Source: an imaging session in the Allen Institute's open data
# A few degrees of gaze decide which cells answer a familiar picture

A mouse trained to report changes in a stream of pictures spent this hour almost entirely declining to do so. It answered 2 of 340 changes. Meanwhile it ran, rested and moved its eyes, and the same eight pictures each appeared more than 550 times.

That left an unusually clear view of what makes a neuron in primary visual cortex respond on one occasion and stay silent on the next. The strongest single answer was where the eye pointed. A shift of a few degrees silenced some cells and recruited others. Running doubled the typical response, but did less for a small group of cells that fired when pictures disappeared. Four other cells did the opposite of the rest and were busiest when the screen was blank.

## The circuit and the experiment

Primary visual cortex is the first cortical stage of vision. Signals from the eye pass through the thalamus, mainly to layer 4, and then up to the excitatory cells of layer 2/3. These cells excite one another, drive local inhibitory neurons and send the result to higher visual areas. Each has a receptive field, a patch of the retina within which a particular arrangement of light and dark excites it.

The recording followed 292 excitatory cells, 175 µm below the surface, in a patch about 350 by 400 µm. The animal was a head-fixed male, nearly four months old, free to run on a disc. Its cells made the calcium indicator GCaMP6f, which brightens when they fire. Cells were found by this brightening, so any that stayed silent throughout are missing. An "event" below is one detected rise in calcium. Events favour bursts and miss many single spikes, so event rates are lower than firing rates.

A natural picture appeared for 250 ms, followed by 500 ms of grey. It repeated several times and then changed, and a prompt lick at the change earned water. Occasionally a flash was omitted. The mouse knew these pictures from 13 earlier sessions. Five minutes of grey came before and after the task, and ten showings of a 30-second film ended the session. The mouse drank the five free rewards given at the start and then largely stopped licking. It ran during 87% of the first ten minutes and 20% of the last ten.

All measurements below come from this one session. Other studies are named where they are used.

## Each flash wakes a handful of cells

The median cell produced 1.3 events a minute during the task. An average flash drew an event from 6 of the 292 cells, against 1 when the flash was omitted. Glow from the surrounding mesh of axons and dendrites inflates these counts, and with it removed a flash recruited 3 to 5 cells. Calcium rises were also very unequal in size: the median brightened a cell by 18%, and one in a hundred by 150% or more.

Eighty-five cells (29%) had a clear response to at least one picture, meaning a consistent average rise of at least 3% after allowing for the indicator's decay. Lowering the bar to 1% doubles that count. Of the 85, 78 responded while the picture was on, and I call them onset cells. Seventy of these reached the criterion for just one picture. Even that picture usually failed to excite them visibly: the median onset cell rose clear of the noise on only 8% of its flashes, and the most dependable on 67%.

Sparse, selective responses are expected in this layer, especially to familiar pictures (Garrett and colleagues, eLife, 2020). The probable cause is strong inhibition combined with a firing threshold that only a well-matched input can cross. But some of the apparent unreliability had a plainer explanation.

## Eye position selects the responding cells

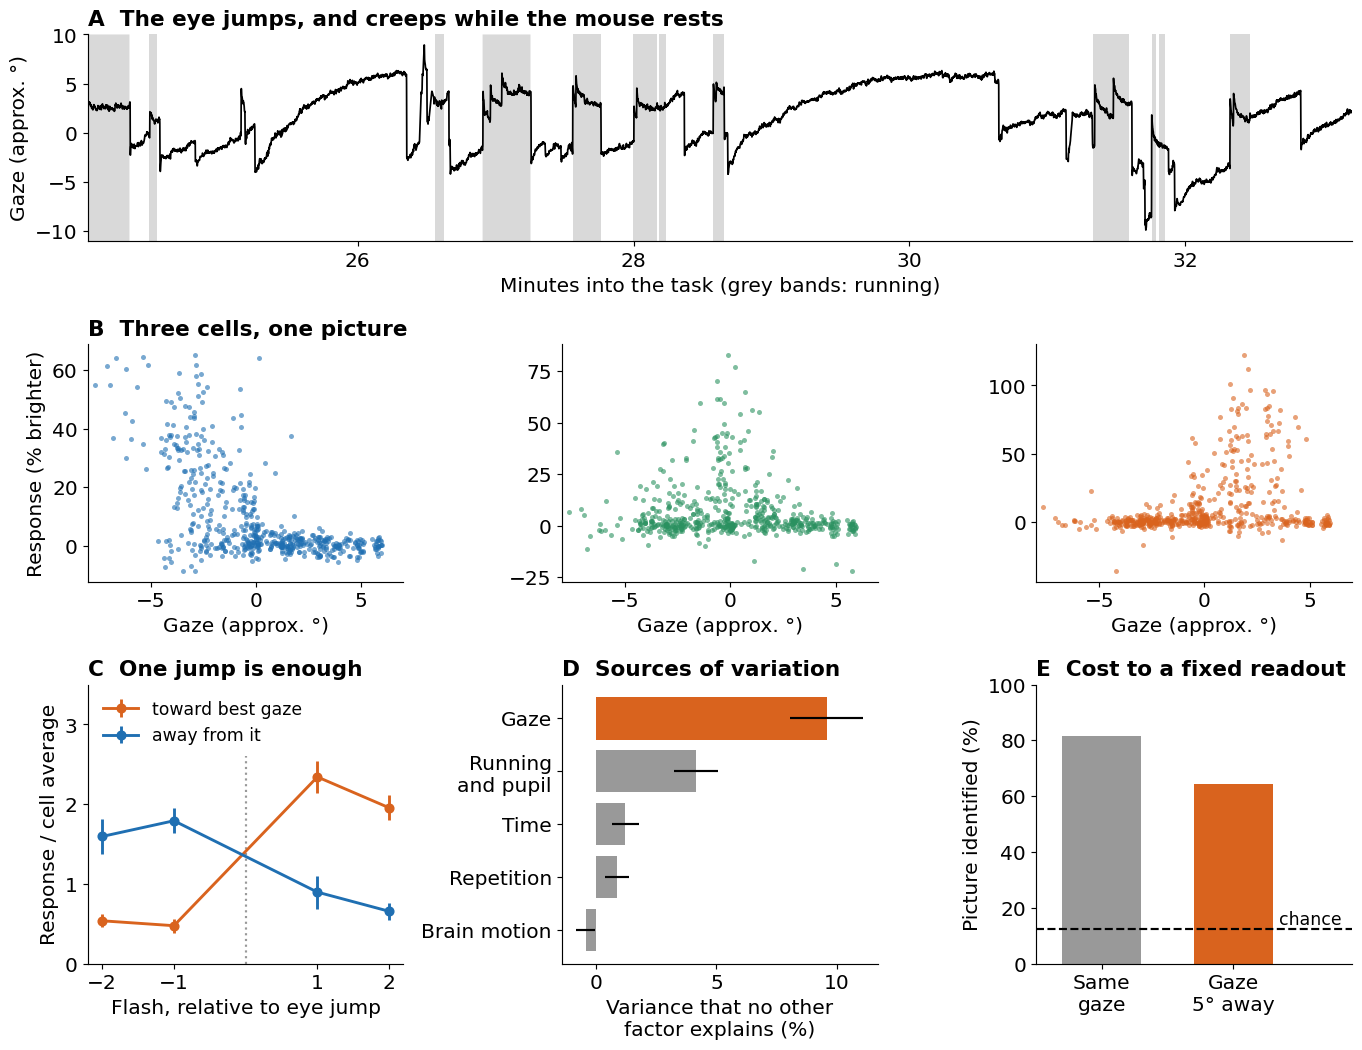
The eye moved mostly sideways, over a range of about 9° (angles assume a standard mouse eye and were not calibrated). It made 389 jumps in the hour, typically of 4°. Between jumps it also crept during rest, in the same direction in all 28 long rests and by a median of 3.5° (panel A).

These small movements mattered to 59 of the 78 onset cells, after allowing for running, pupil size, elapsed time and brain motion. At its worst eye position, the median onset cell gave 17% of the response it gave at its best, measured on trials not used to choose those positions. Among the sensitive cells, a shift of about 2.4° from the best position halved the response. Panel B shows three cells that preferred the same picture, with one dot per flash. One responded with the eye to one side, one with it centred, and one with it to the other side.

The switch took a single eye movement (panel C). When the eye jumped towards a cell's preferred position in the middle of a run of identical flashes, the response rose from 0.5 to 2.3 times that cell's average. A jump away cut it from 1.8 to 0.9. Because preferences differed, gains and losses partly cancelled. In the resting mouse, the summed onset response to a given picture typically differed 1.6-fold between its best and worst eye positions, and threefold for one picture. Only when averaged over all eight pictures was the total nearly steady.

Gaze accounted for 10% of the flash-to-flash variance in a way no other factor could, against 4% for running and pupil together (panel D). Taken alone, gaze and behavioural state predicted about equally well, but more of the state effect overlapped with other factors. All factors together explained a quarter of the variance, and about half in the 20 strongest cells. Much remains unexplained.

The effect held both within rest and within running. It persisted when the brain was steady under the microscope, with the worst position giving 27% of the best. The tissue did shift by about a micrometre with gaze, but the cells' resting brightness changed by well under 1%, too little for them to be slipping out of focus. The surrounding mesh, which averages many neurons, showed only a weak version (83%).

The likely mechanism is that each movement slides the picture across receptive fields fixed to the retina. An edge that fitted a cell's excitatory zone moves onto its inhibitory flank, and the firing threshold turns a modest loss of input into silence. The alternative, a general eye-position signal delivered to the cortex, fits poorly. The population's response to one picture predicted gaze well (correlation 0.64), but the same rule was useless for other pictures (0.03). On a grey screen, the cells' events predicted gaze only weakly (about 0.3).

This has two consequences. First, some of what looks like shared noise between neurons is shared gaze. Cells that preferred the same picture and similar eye positions fluctuated together (correlation 0.24), while those with opposite gaze preferences did not (−0.02). Allowing for state and time lowered the first figure to 0.16, and adding gaze lowered it to 0.10. Second, the code tolerates displacement only partly. A fixed readout that identified the picture on 82% of flashes at one eye position managed 64% when the eye was 5° away (panel E). Thirteen sessions of experience had not made these cells indifferent to where the picture fell.

## Running doubles onset responses and does less for offset responses

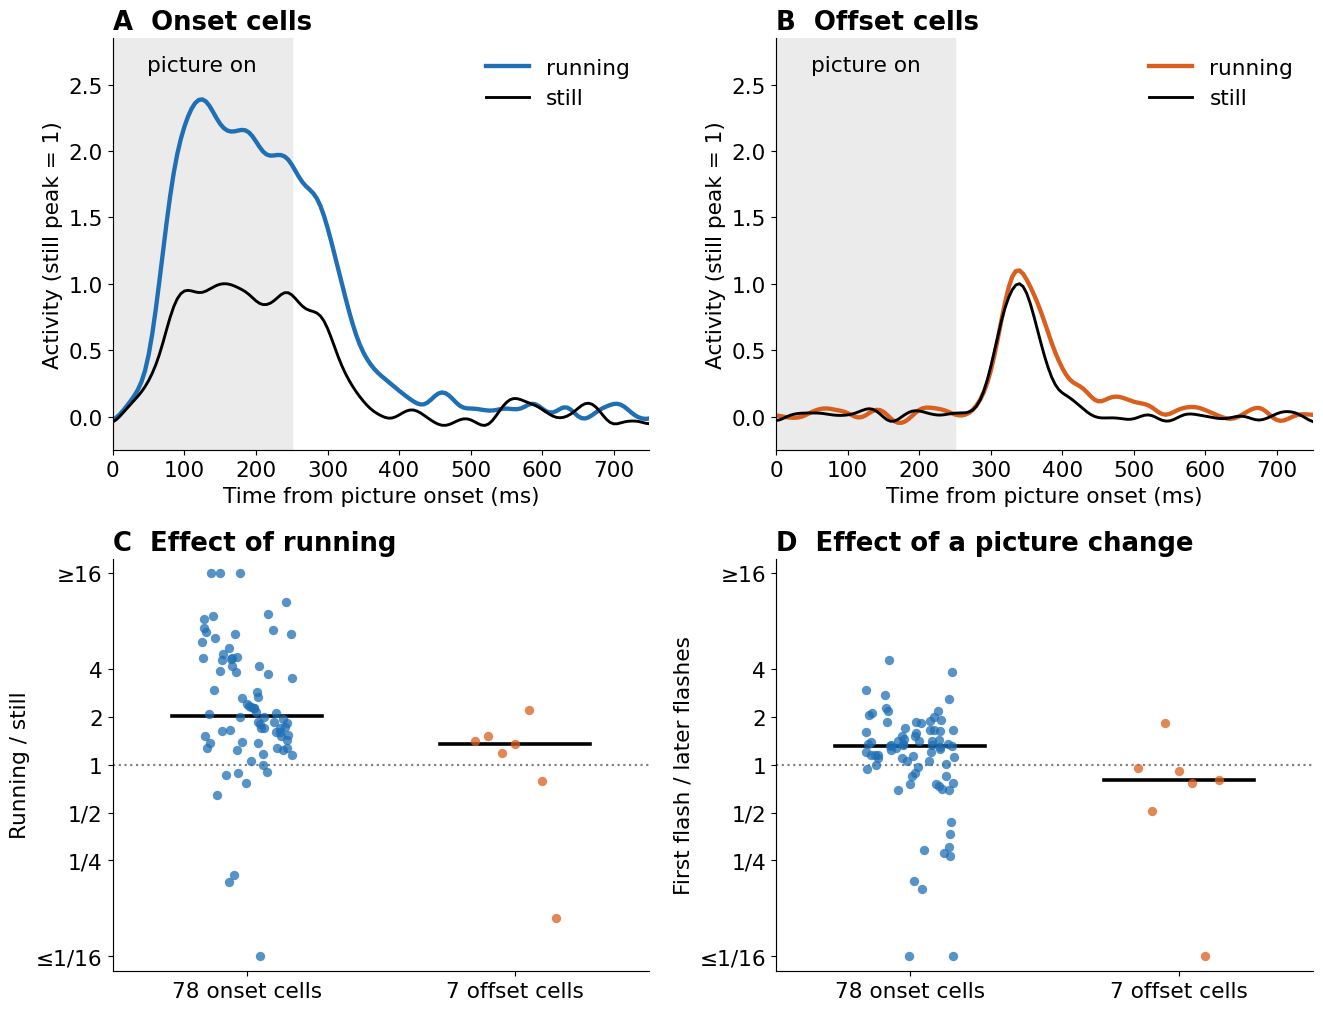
The stronger onset cells reached half their peak activity about 85 ms after a picture appeared, and stayed above that level for about 160 ms. The other seven responsive cells were nearly silent throughout the picture. They fired a volley that peaked 65 to 115 ms after it vanished and lasted only 50 to 70 ms, close to the limit of the recording's resolution (panels A and B).

These offset cells were selective too, so they reported which picture had just ended. The strongest fired after 66% of the flashes of its two favourite pictures. It depended on gaze like the onset cells, firing on 89% of those flashes with the eye to one side and 26% with it to the other. It never fired at the corresponding moment of the 172 omitted flashes. Its volley therefore needed a real picture and was not driven by the rhythm of the task.

At matched gaze and time in the session, running doubled the median onset response, and about nine in ten of these cells increased (panel C). For offset cells the median factor was 1.35, with an uncertainty range of 0.9 to 1.7. Five of them gained, including the strongest, while one weakened a little and one fell almost silent. Running did not simply excite the network, since it brought no consistent rise in the average event rate on the grey screen. It amplified visual drive.

Stronger visual responses during locomotion are well established. A common explanation is that inhibitory VIP neurons silence inhibitory somatostatin neurons and so release the excitatory cells, although both types can become more active during running (Pakan and colleagues, eLife, 2016). My guess is that offset cells fire on release from inhibition by the picture, through a route that gains less from running. They might instead respond to the local brightness step back to grey. Seven cells are few, and the difference between the groups is tentative: it became marginal once pupil size was also allowed for.

## The cortex registered the changes the mouse ignored

The first flash of a new picture drove onset cells about 1.3 times as strongly as later repeats (panel D above). The advantage was 1.10 on the second flash and essentially gone by the third. Across the whole population, with the surrounding glow removed, a change drew events from about 30% more cells than a repeat did. Offset cells showed no such preference (0.8).

The information needed for the task was present. On the changes the mouse let pass, this one patch of cortex identified the new picture from a single flash 88% of the time, where chance is 12.5%. Over all flashes, accuracy was 93% during running and 74% at rest.

Some of that information apparently reached the legs. When the mouse was running at an unanswered change, it slowed by 5.8 cm/s from about 28 cm/s within roughly half a second. After an ordinary repeat it slowed by 1.6 cm/s. The difference came from the first half hour and was undetectable in the second. Omitted flashes also slowed the mouse, so this may be a general reaction to a break in the pattern.

The enlarged first response is most simply explained by adaptation: repetition weakens the inputs that a picture uses, and a new picture finds fresh ones. It evidently needs neither licking nor reward. The failure to perform probably lay in motivation or in the decision to act, though two successes are too few to compare answered and unanswered changes.

## Responses faded over the hour

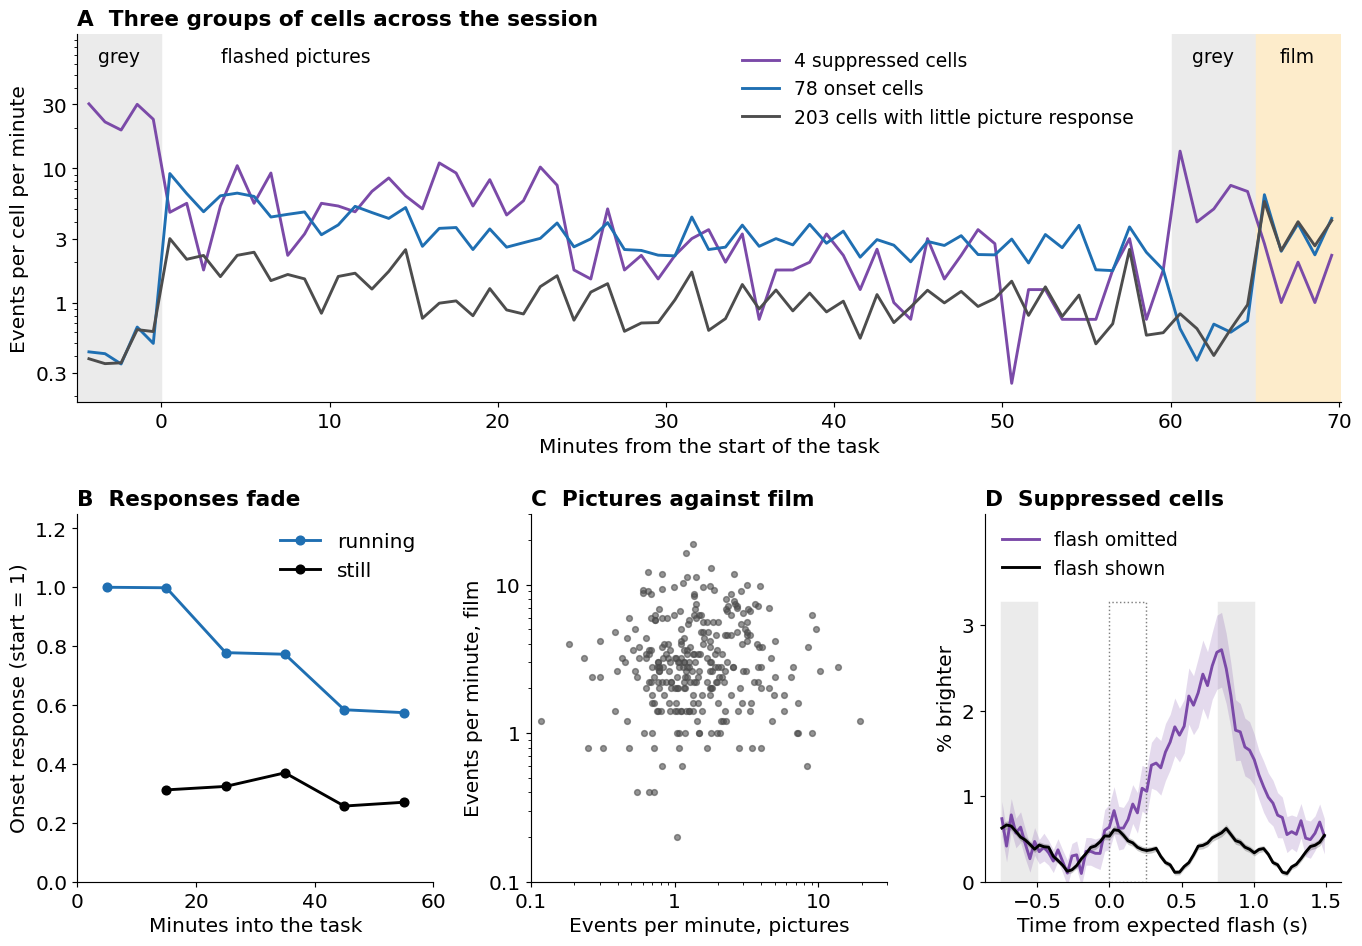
Onset responses during running fell to 57% of their starting size by the last ten minutes (panel B). Responses at rest were already small by the second ten minutes and then fell less, by about a quarter once gaze was allowed for. The change was uneven. With gaze and running held constant, 37 of the 78 cells lost more than half their response over the hour, while 17 more than doubled theirs. Estimates for single weak cells are noisy.

Simple loss of signal is an unlikely cause. Resting fluorescence fell by only about 3%, and a cell's dimming did not predict its fading. Nor did the mouse look drowsier while running, since its pupil was 16% wider at the end than at the start.

Habituation is one candidate. Repeated stimuli depress responses in layer 4 over seconds and minutes, although the faster decline disappears for highly familiar stimuli (Chaloner and Cooke, Frontiers in Cellular Neuroscience, 2022). Layer 2/3 could inherit such a depression. Because the loss was clearest during running, a weakening of the boost from running is another possibility. One observation counts against a purely picture-specific account: the cells that preferred a blank screen, described below, also faded. A slow change of state could contribute. So could a drift in focus, since the tissue crept about 11 µm sideways over the hour, and some cells dimmed by a tenth while others brightened.

## The film recruited cells the pictures had left quiet

The tissue was far from exhausted. The film evoked three times the total activity of the last ten minutes of pictures, and 1.5 times that of the first ten. Its first showing was more than twice as effective as the average later one. The 203 cells with little picture response went from 1.0 to 3.8 events a minute, matching the onset cells (panel A).

A cell's activity during the pictures said almost nothing about its activity during the film (panel C). The rank correlation was 0.07, although the ranking was repeatable within the pictures (0.89) and within the film (0.76). Time alone reshuffled it less, leaving a correlation of 0.48 between the first and last ten minutes of pictures. Of the most active tenth of cells in each condition, 29 apiece, only two were shared. By a strict criterion, 97 cells followed the film consistently across showings. They made up 31% of the picture-responsive cells and 34% of the others.

Among the cells active enough to be found, then, there was little sign of a permanently active elite and a permanently quiet majority. Many quiet cells were probably waiting for a feature that eight still pictures, seen from a narrow range of eye positions, never supplied. The film offered motion and many more patterns, and was probably less familiar. This session cannot separate those advantages.

## Four cells preferred an empty screen

During the opening grey period the median cell produced one event every five minutes. Four cells produced 17 to 33 a minute, at similar rates whether the mouse ran or stood still. Together they supplied 69% of the summed event activity of the whole field. They lay 60 to 320 µm apart, so they were not fragments of one neuron.

When the pictures began, their activity fell by 75 to 97%. It rebounded when grey returned an hour later, although only to about 30% of the original event rate and, because the events were smaller, a tenth of the original total. The film suppressed it again.

When a flash was omitted, their activity climbed steadily through the gap until the next picture cut it off (panel D). Their event rate was 14 a minute during omissions and 3 during ordinary flash cycles, with two of the four supplying three quarters of the omission events. The population as a whole showed no burst at an omission.

A similar ramp is known in VIP inhibitory neurons in this task, and ramping between flashes is rare in excitatory cells (Garrett and colleagues, 2020). It is tempting to read it as a signal that an expected picture is missing. For these four cells, something simpler is enough. Their rate during omissions in the first 20 minutes, 21 a minute, did not exceed their average of 25 on the opening grey screen, when no flash was due. Each picture probably recruits inhibition that holds them down, and an omission gives them time to recover. Whether they form a distinct excitatory type, or are simply the cells that rest nearest to threshold, is unknown.

